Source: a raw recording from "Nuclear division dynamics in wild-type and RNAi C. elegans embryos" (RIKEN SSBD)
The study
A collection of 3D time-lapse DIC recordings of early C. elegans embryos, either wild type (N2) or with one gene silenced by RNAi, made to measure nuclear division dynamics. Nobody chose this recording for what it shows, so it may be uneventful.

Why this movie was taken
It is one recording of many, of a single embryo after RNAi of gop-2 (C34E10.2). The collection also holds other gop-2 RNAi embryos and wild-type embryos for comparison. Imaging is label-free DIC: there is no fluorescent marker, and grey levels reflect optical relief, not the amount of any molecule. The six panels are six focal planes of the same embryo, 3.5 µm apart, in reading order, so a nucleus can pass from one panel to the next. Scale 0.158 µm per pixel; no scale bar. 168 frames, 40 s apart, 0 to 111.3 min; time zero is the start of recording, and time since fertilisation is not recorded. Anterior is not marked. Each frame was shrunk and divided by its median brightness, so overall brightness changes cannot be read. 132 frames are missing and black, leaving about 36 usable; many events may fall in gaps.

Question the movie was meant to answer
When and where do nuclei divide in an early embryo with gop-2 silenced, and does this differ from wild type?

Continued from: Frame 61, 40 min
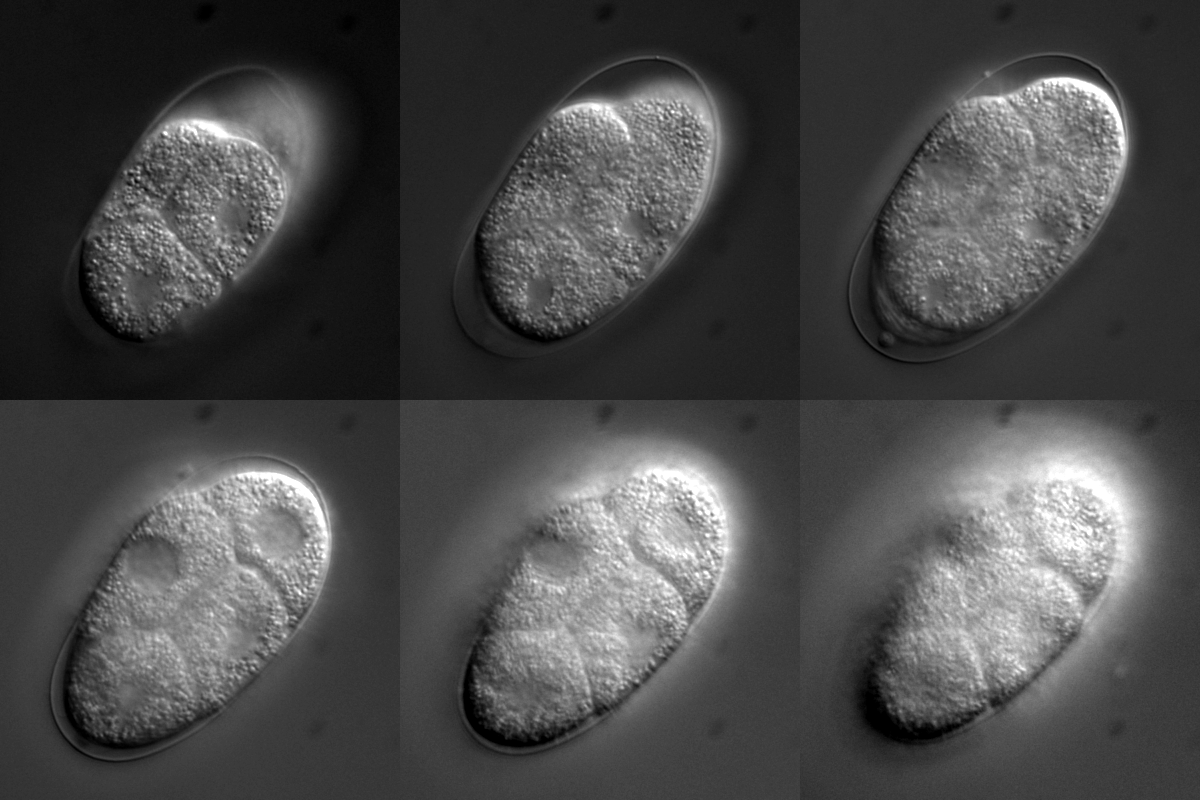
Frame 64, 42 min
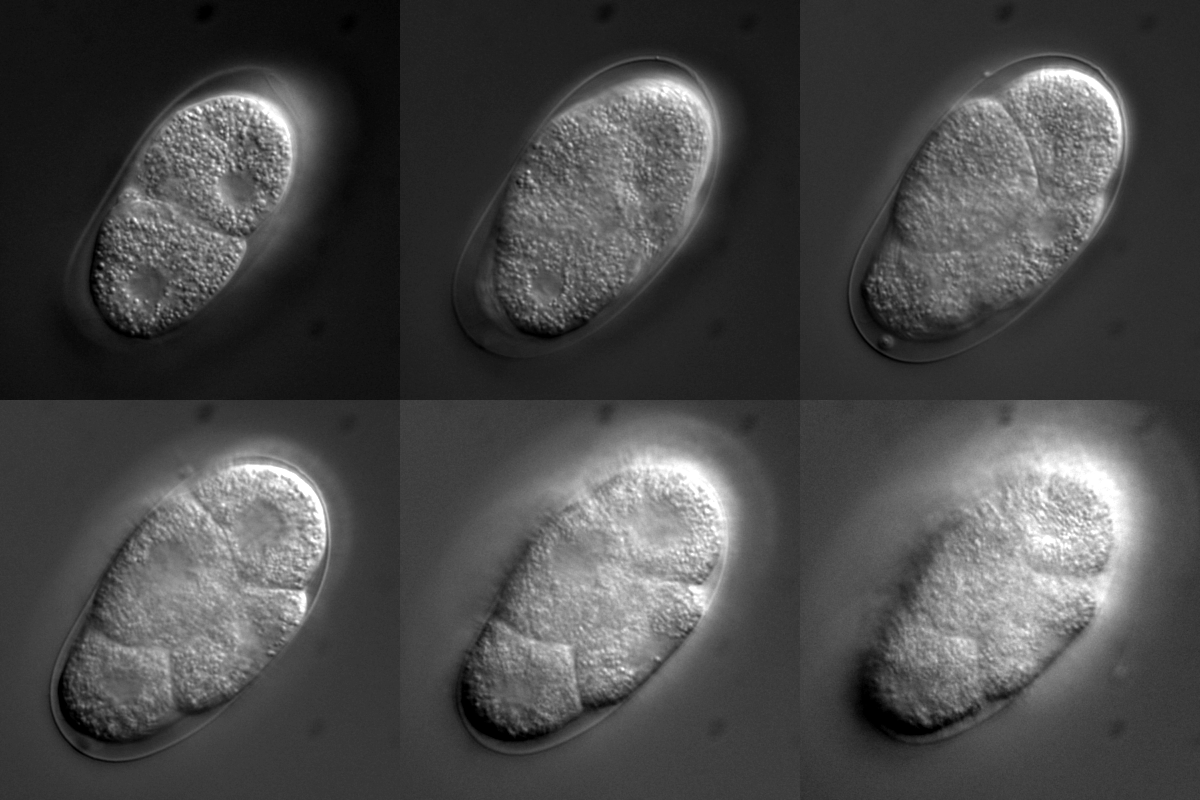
ABa and ABp are now probably completing division along the viewing axis, with each cell's chromosomes parting toward opposite faces of the embryo. ABa shows one clearing in the upper planes and a fainter one in the lower planes, where its outline has become smaller and angular. The furrows themselves lie nearly parallel to the focal planes, so closure cannot be judged.

The upper part of ABp has moved toward P2's end, and the upper ABa–ABp boundary now lies well posterior to the lower one. Upper and lower AB daughters are therefore offset along the long axis. In wild type, chiral cortical flow and spindle skew move right daughters behind left ones, establishing handedness. This offset fits that process, but the panel order does not reveal which side faces us.

EMS's previously sharp nucleus has faded, probably approaching envelope breakdown, although tilt could contribute. P2's remains recognisable, preserving the usual order, with no obvious gop-2 defect.

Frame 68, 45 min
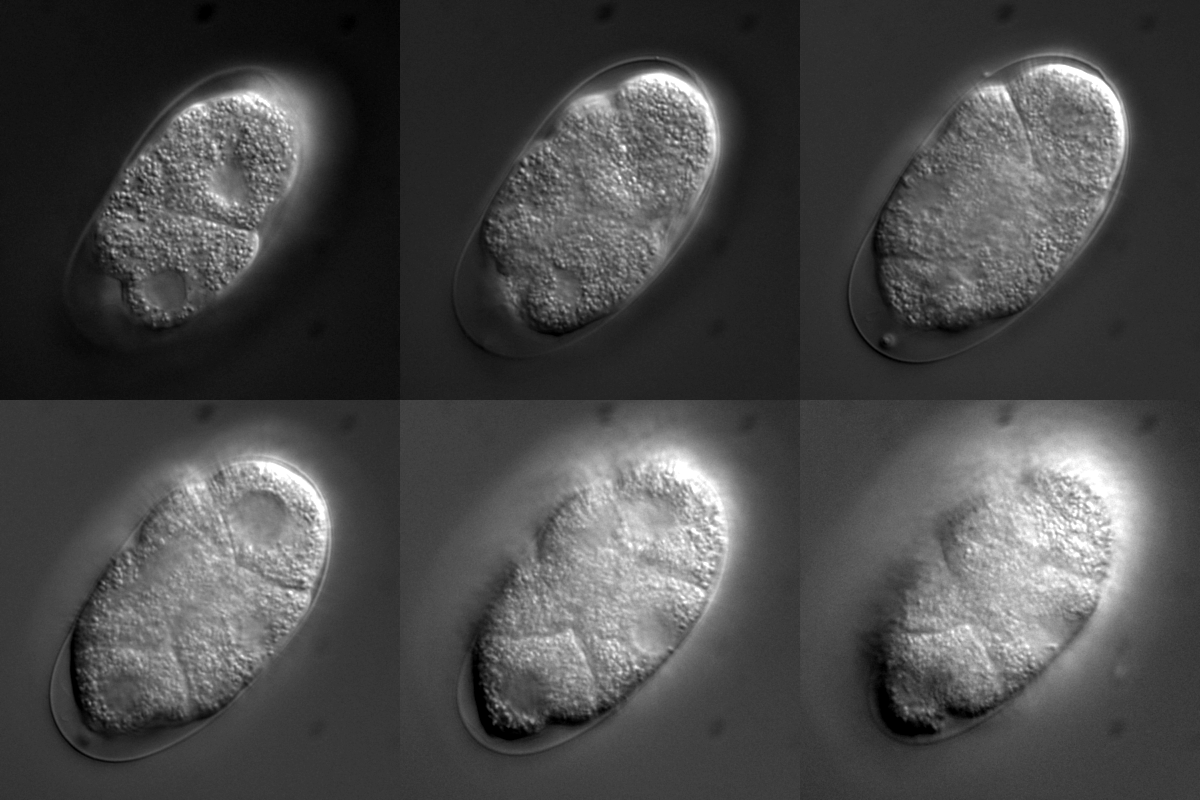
The AB daughters have left mitosis, making this a six-cell embryo: ABa and ABp have each produced two cells, while EMS and P2 remain undivided or unfinished. Distinct granule-free nuclei now sit in the two upper AB cells, and in the lower daughter of ABp where only a vague clearing lay before; the lower ABa daughter's is fainter. Synchronous envelope reassembly and nuclear import probably explain this, supporting the division along the viewing axis inferred at 42 min.

The upper nuclei lie posterior to their lower sisters in both pairs, so the skew has persisted. If handedness is normal, the lower cells are the left ones. The upper ABa daughter has also pulled back from the anterior shell.

EMS lacks a sharp nucleus and its outer surface has become indented in lower planes, so it is probably in anaphase or starting to furrow, though neighbours pressing on it could also reshape it. P2 keeps a large, intact nucleus. The AB, EMS, P2 order still looks wild type.

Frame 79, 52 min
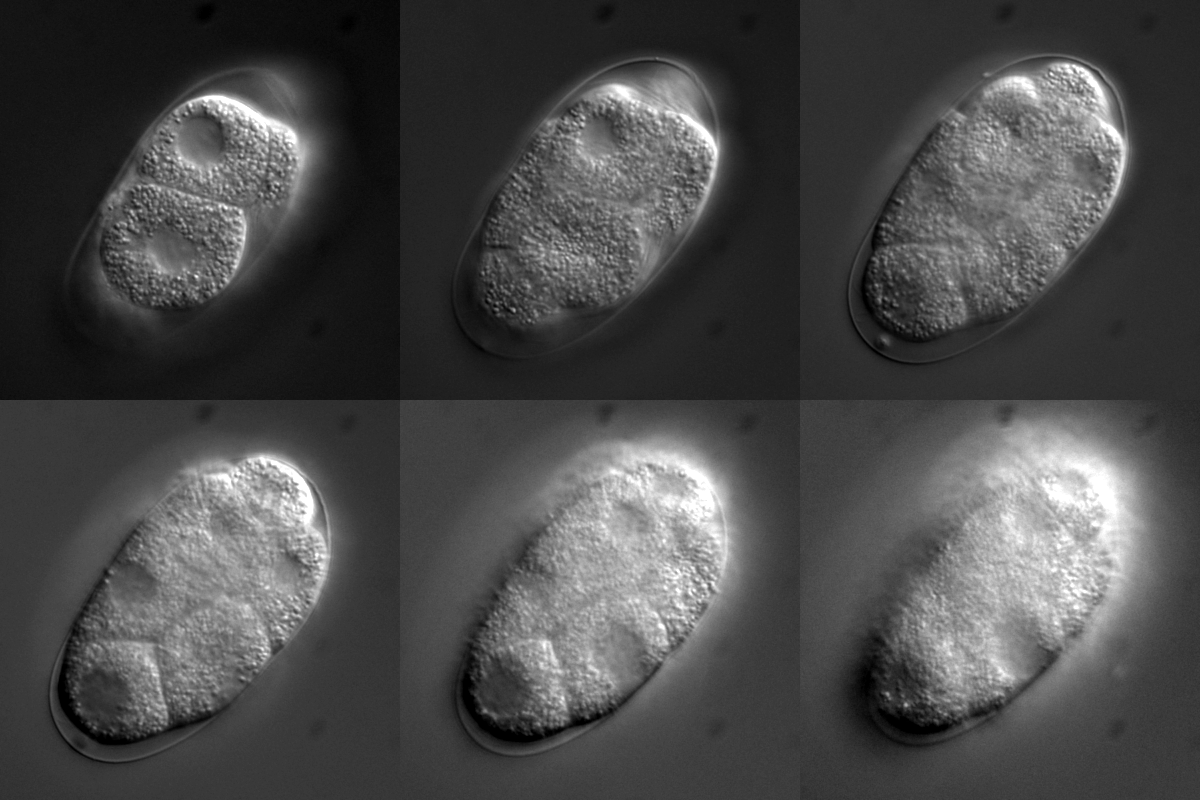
The embryo has probably reached eight cells, with EMS and P2 both dividing during the unrecorded gap. P2's large nucleus and broad posterior cell are gone. A small rounded cell, probably P3, now sits at the posterior pole, set off by clefts, with a larger dorsal neighbour, probably C. Unequal cleavage in this lineage normally concentrates germline determinants in the smaller P3. Along the ventral side, EMS has been replaced by two clearings, the anterior probably the MS nucleus and the posterior probably E. This supports the EMS division suspected at 45 min and its orientation along the long axis; whether E acquired gut fate cannot be seen.

The four AB daughters remain in interphase with large nuclei, clearest in the two upper cells. The lower ABp daughter has shifted anteriorly and its upper sister posteriorly, so the left-right skew has strengthened as the cells repack.

Arrangement and approximate timing still look normal, though the gap hides the exact EMS–P2 lag.

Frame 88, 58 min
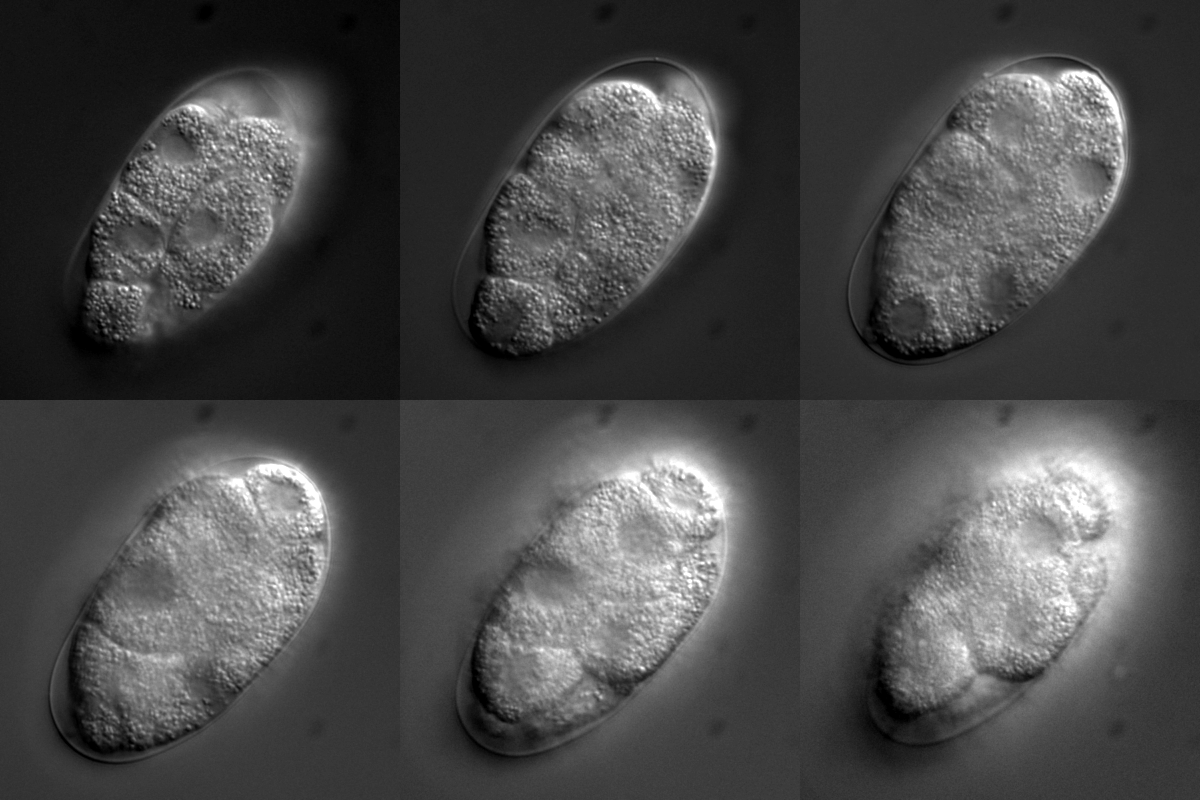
The four AB daughters have probably all divided, giving eight AB cells and a roughly 12-cell embryo. At 53 min the two large upper AB nuclei were losing their crisp outlines, consistent with prophase or early envelope breakdown. Spindle assembly and cleavage fell in the gap that followed. The uppermost plane, previously filled by those two cells, now contains several smaller ones with three reformed nuclei, and a new cell fills the anterior end with its nucleus just below. New boundaries and clearings in lower planes suggest the lower AB cells divided too, but their pairs cannot be traced.

The slower lineages have not divided. A large nucleus on the ventral side, in the place MS held at 52 min, is still sharp; the one behind it, probably E, also remains, and P3 and C keep distinct nuclei at the posterior end. In wild type, AB descendants cycle faster than MS, E, C and P3, so this lag fits. Mitotic entry came about 14 min after the preceding AB round, matching the interval before that, so gop-2 RNAi causes no obvious progressive slowing here.

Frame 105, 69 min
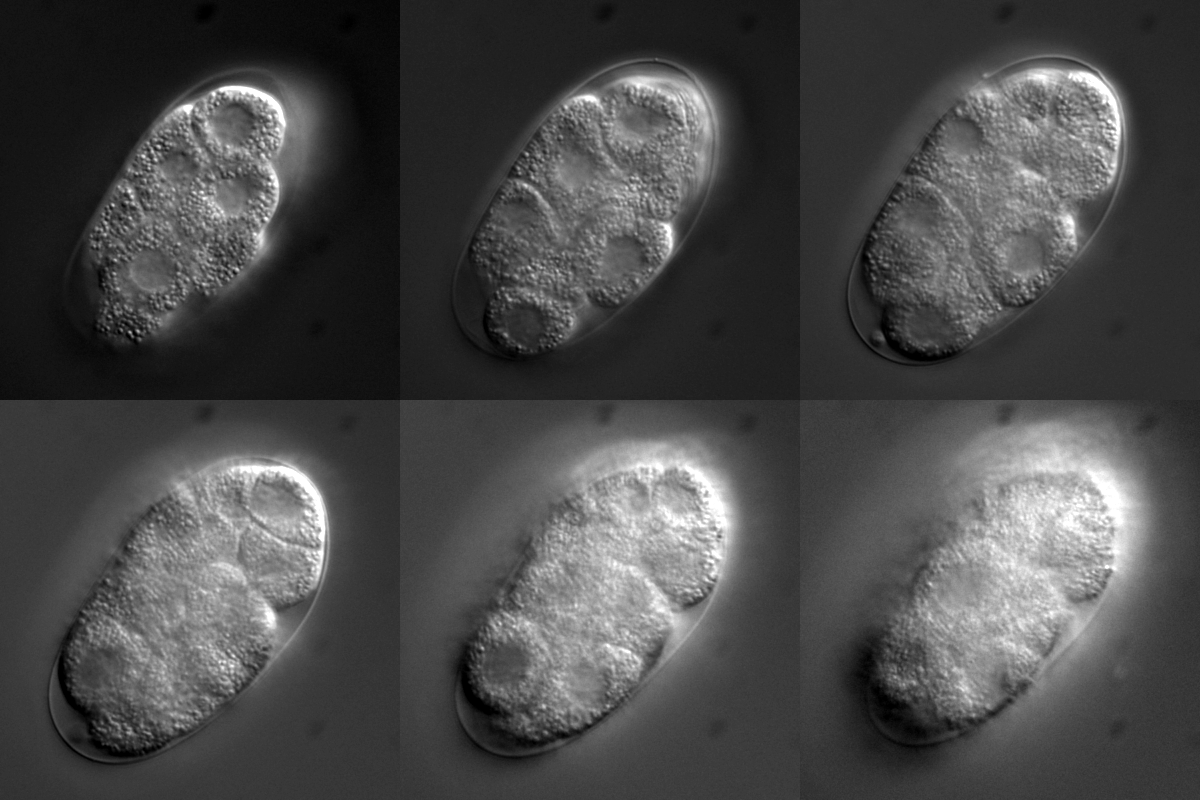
The embryo has rebuilt large interphase nuclei, and MS and E have probably each divided during the 11-minute gap. Several sharp, granule-free nuclei fill the upper planes where smaller, newly reformed ones lay at 58 min, fitting continued nuclear import and, presumably, DNA replication. Three of them lie in a row along the ventral side, the arrangement that MS and E daughters take up in a wild-type embryo of this collection just after those two cells divide. The divisions themselves were not recorded, so these identities are probable, not traced.

On the dorsal flank, clefts set off a rounded cell with a large nucleus. At the anterior end, a small cell with a crisp nucleus bulges toward the polar-body side and is probably AB-derived.

At the posterior tip, a cell with a large, crisp nucleus fits P3, still undivided. A sharp boundary separates it from a larger dorsal neighbour, probably of the C lineage, whose nucleus is indistinct. P3's lag fits the normally slow germline cycle.

If the other upper nuclei belong to the eight AB cells, they remain intact about 16 min after the previous AB entry into mitosis. In wild type, AB cycles lengthen gradually, so this does not establish a gop-2 delay.

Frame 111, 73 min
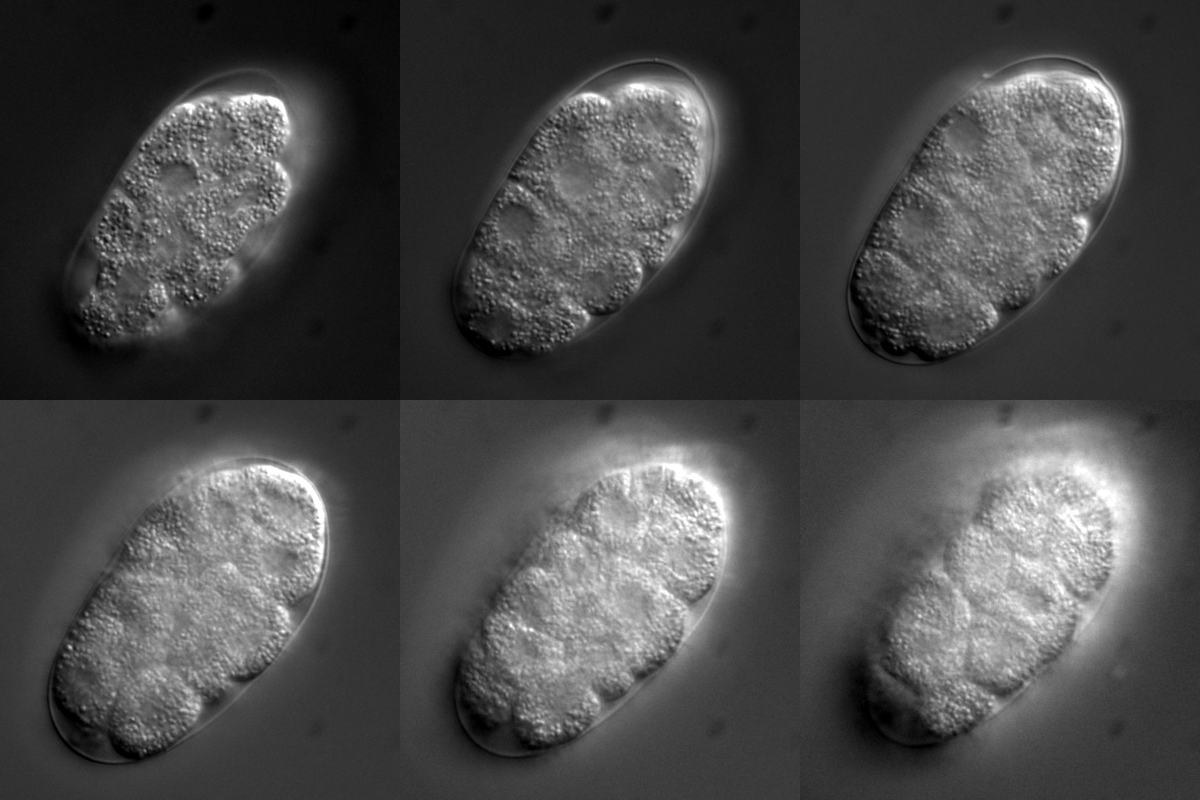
The embryo has started another round of mitosis, probably the eight AB cells dividing toward sixteen. Several nuclei in the upper and anterior regions, crisp at 69 min, have lost their outlines or left only vague clearings, consistent with envelope breakdown or very recent division. Mitotic entry about 16 to 20 min after the previous AB round is slightly longer than before, matching the gradual wild-type lengthening, so gop-2 RNAi shows no obvious arrest or delay.

The row of nuclei along the ventral side stays sharp, so the embryo is not dividing all at once. These are probably MS and E daughters, which normally cycle more slowly than AB cells; a wild-type embryo of this collection keeps the same ventral row intact through this AB round. On the dorsal flank, the rounded cell with a large nucleus has given way to smaller profiles between new clefts, suggesting division. In the deepest plane, several smaller cells now show clear boundaries, although tissue moving into focus could contribute.

At the posterior tip, the crisp nucleus of the probable P3 cell has been replaced by a vague clearing. P3 may be entering mitosis, but a shift in focus would look similar, so no daughters can be claimed.

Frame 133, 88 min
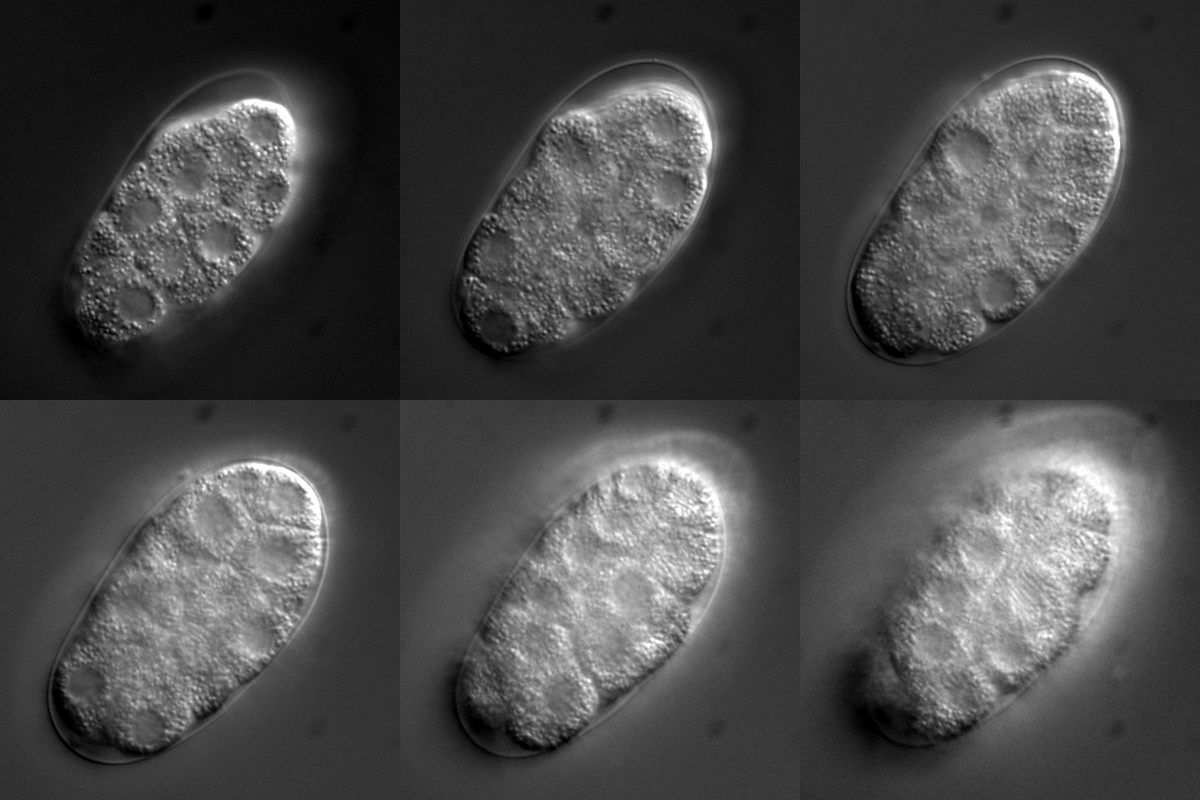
The AB lineage has probably reached sixteen cells, putting the embryo in the mid-20s. By 77-78 min, small reformed nuclei had appeared where 73 min showed blurred mitotic clearings, including at the anterior end, and they then enlarged as cells flattened together. At 88 min the upper surface carries a tight array of crisp nuclei, showing that the round finished and the cells re-entered interphase.

At the posterior tip, the place of the single large-nucleated cell had been taken by 77 min by a smaller round cell with a smaller nucleus, behind a sharp curved boundary. This fits P3 dividing into P4 and D, though lineage cannot be traced through the gaps.

Divisions remain staggered. Large ventral nuclei still intact at 81 min, probably MSa and MSp, have given way to smaller ones by 88 min. A third ventral nucleus, probably an E daughter, stays large and undivided. In wild type, MSa and MSp cycle in about 22-24 min but Ea and Ep in 40-42 min [PMC4152275], because E daughters introduce a long pause. In the deepest planes near the posterior, radially aligned yolk suggests another mitosis.

The probable E nucleus lies about 2 µm further from the ventral shell than at 77 min. Ingression of Ea and Ep normally starts near the 26-cell stage [PMC3583717], but nuclear growth could explain part of so small a shift.

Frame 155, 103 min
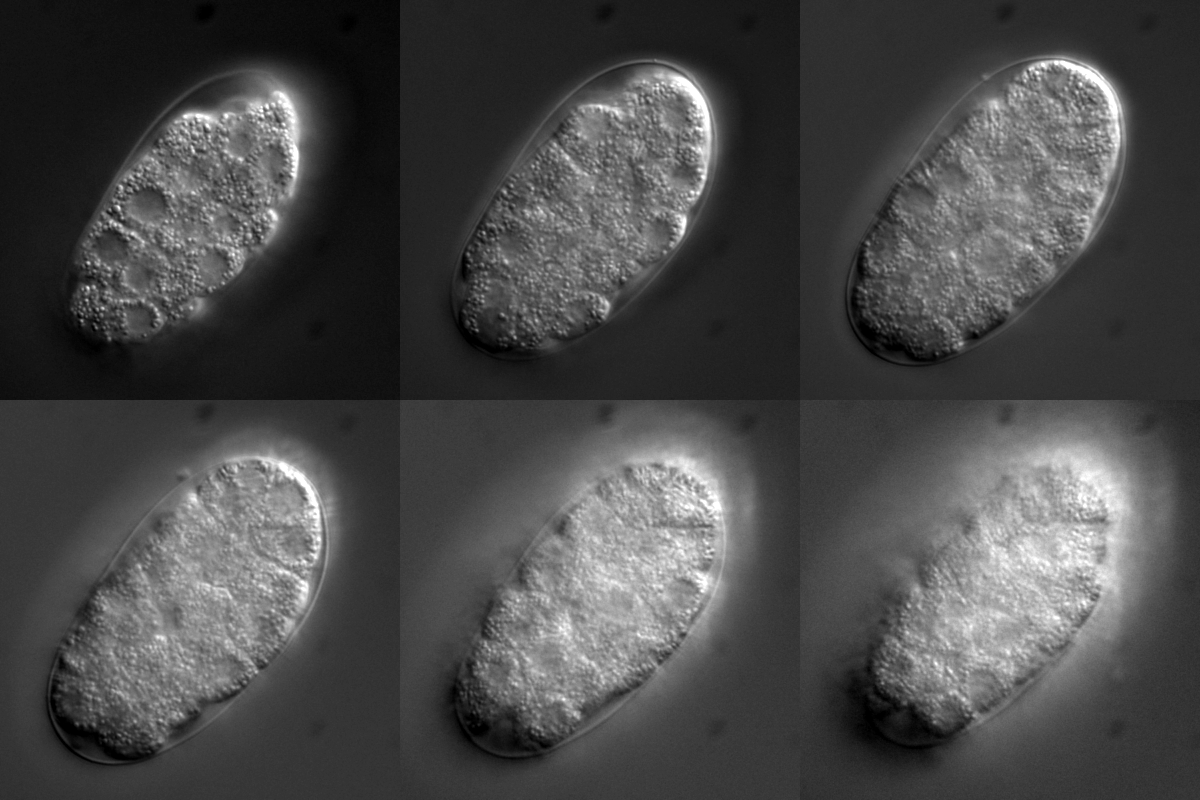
The embryo has probably carried most of its sixteen AB cells through another division, toward 32 AB cells and a total somewhere in the 40s. At 91 min the upper and internal nuclei were still large and crisp. By 97 min several had blurred, and a deep notch set off rounded cells on the posterior dorsal flank, so the round was under way. By 103 min many nuclei are smaller and more closely spaced, with new clefts scalloping the surface and a sharp curved boundary near the posterior end. Cleavage without growth halves the cytoplasm each round, and freshly reformed nuclei have had little time for import.

Divisions remain asynchronous: one ventral nucleus in the uppermost plane is still much larger than its neighbours, probably in a slower-cycling MS descendant. The large, deeper ventral nucleus that probably belongs to an E daughter was crisp at 91 min, faint at 97 min and cannot be found at 103 min. It may have entered mitosis, as E daughters normally do about 40 min after birth [PMC4152275], or moved out of focus.

AB entered this round at least 18 min after the last, fitting wild-type lengthening and arguing against a gop-2 arrest. The ventral surface steps inward from the shell near the posterior end, where E daughters normally ingress, but no cell can be followed inside.

